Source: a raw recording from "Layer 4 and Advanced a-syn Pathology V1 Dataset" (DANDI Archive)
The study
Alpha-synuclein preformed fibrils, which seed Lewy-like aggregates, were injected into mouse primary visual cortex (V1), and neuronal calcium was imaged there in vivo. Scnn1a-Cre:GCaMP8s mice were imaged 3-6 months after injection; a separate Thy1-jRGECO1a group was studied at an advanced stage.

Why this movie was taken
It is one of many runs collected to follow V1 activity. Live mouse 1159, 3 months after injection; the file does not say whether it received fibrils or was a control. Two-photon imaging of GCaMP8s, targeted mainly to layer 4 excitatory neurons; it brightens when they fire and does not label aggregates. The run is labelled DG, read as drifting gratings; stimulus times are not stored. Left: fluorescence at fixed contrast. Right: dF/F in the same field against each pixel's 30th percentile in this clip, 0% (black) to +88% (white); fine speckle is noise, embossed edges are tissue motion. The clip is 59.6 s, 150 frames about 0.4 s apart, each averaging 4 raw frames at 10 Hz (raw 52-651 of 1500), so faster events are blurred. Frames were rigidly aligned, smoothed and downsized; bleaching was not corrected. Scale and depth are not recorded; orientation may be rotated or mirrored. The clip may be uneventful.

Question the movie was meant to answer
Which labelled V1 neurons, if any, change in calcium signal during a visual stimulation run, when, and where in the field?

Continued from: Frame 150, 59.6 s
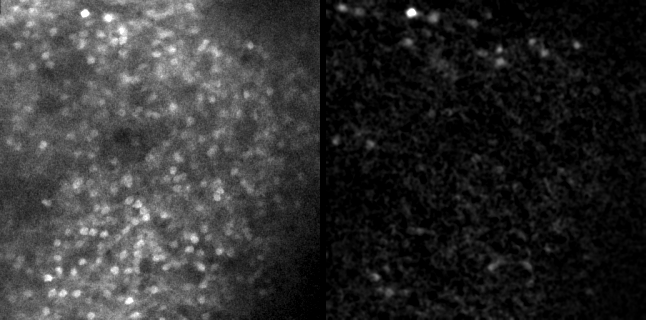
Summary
Layer 4 excitatory neurons receive thalamic visual input. When they spike, calcium enters and GCaMP8s brightens until the calcium is cleared. In this clip the network fired sparsely, and the active set kept changing. At 0.0 s about two dozen somata were raised among many silent neighbours. One lower-cluster neuron stayed near the top of the scale for about 11 s and faded by 13.6 s; several others held for 5-8 s, while many took short turns. Activity moved into more of the lower cluster at 8.4-9.6 s, then to scattered cells at 10.4-11.2 s. After a lull from 13.6 s, a new set, including a trio beside the dark patch, responded at 16.8-21.6 s. Activity was mostly weak from about 25 to 34 s, then returned as small, staggered responses. The whole field sank together at 34.0 and 46.4 s, probably through focus shifts. Upper-tissue and top-margin neurons led the final recruitment from 55.2 s, and one was near maximal at 59.6 s. Tissue shifts of under a pixel explain little of the shared haze.

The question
The movie answers this partly. It shows that a small minority of labelled neurons changed, when, and where: the upper edge, around the dark patch and the lower cluster at 0.0-9.6 s, cells around the dark patch and in the sparse flank at 18.8-21.6 s, and top-margin neurons at 55.2-59.6 s. Some cells returned: a sparse-flank neuron active at 18.8-21.6 s flared again at 48.8 s, and a lateral-margin soma fired in several episodes after 42 s. Compact somatic signals that outlast the falling haze, as at 19.2 and 56.4 s, are the best evidence of firing. Weak or edge-like signals, such as the lower-tissue arcs at 59.6 s, are not secure. Without stimulus times, no response can be assigned to a grating or called tuned, and a spontaneous-activity run of the same mouse shows similar sparse, shifting activity. Focus changes and a loss of about 15% of mean fluorescence through the clip, probably partly bleaching, inflate early readings relative to late ones. The treatment remains unknown.

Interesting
First, the lower-cluster neuron stayed strong for about 11 s, longer than any other responder at that level. This could mean persistent firing, broad tuning or abnormal excitability; fibril seeding raised cortical activity in another mouse study (PMC8643497), but this animal's treatment is unknown. I am confident in the prolonged signal but not its cause, and touching cells could contribute. Targeted electrical recording and repeated, timed gratings would test it.

Second, the trio beside the dark patch was active together at 18.8-21.2 s, dimmed, and rose together again at 20.4 s, most strongly in one cell. Shared input with different strength or timing could explain this. Confidence is low to moderate from one episode. Trial-by-trial correlations, with and without gratings, would test it, as would paired recordings.

Third, the haze rose and collapsed by 10-20% within 0.4-1 s, often with little somatic recruitment and only a weak link to lateral movement. Swings of the same size occur in the spontaneous run, so they need no grating. Arousal-linked activity in labelled neurites or small depth changes could produce them; neuropil in mouse V1 is known to fluctuate coherently (PMC5519560). I am unsure which dominates. Pupil and running records, plus a calcium-insensitive structural marker, would separate these.

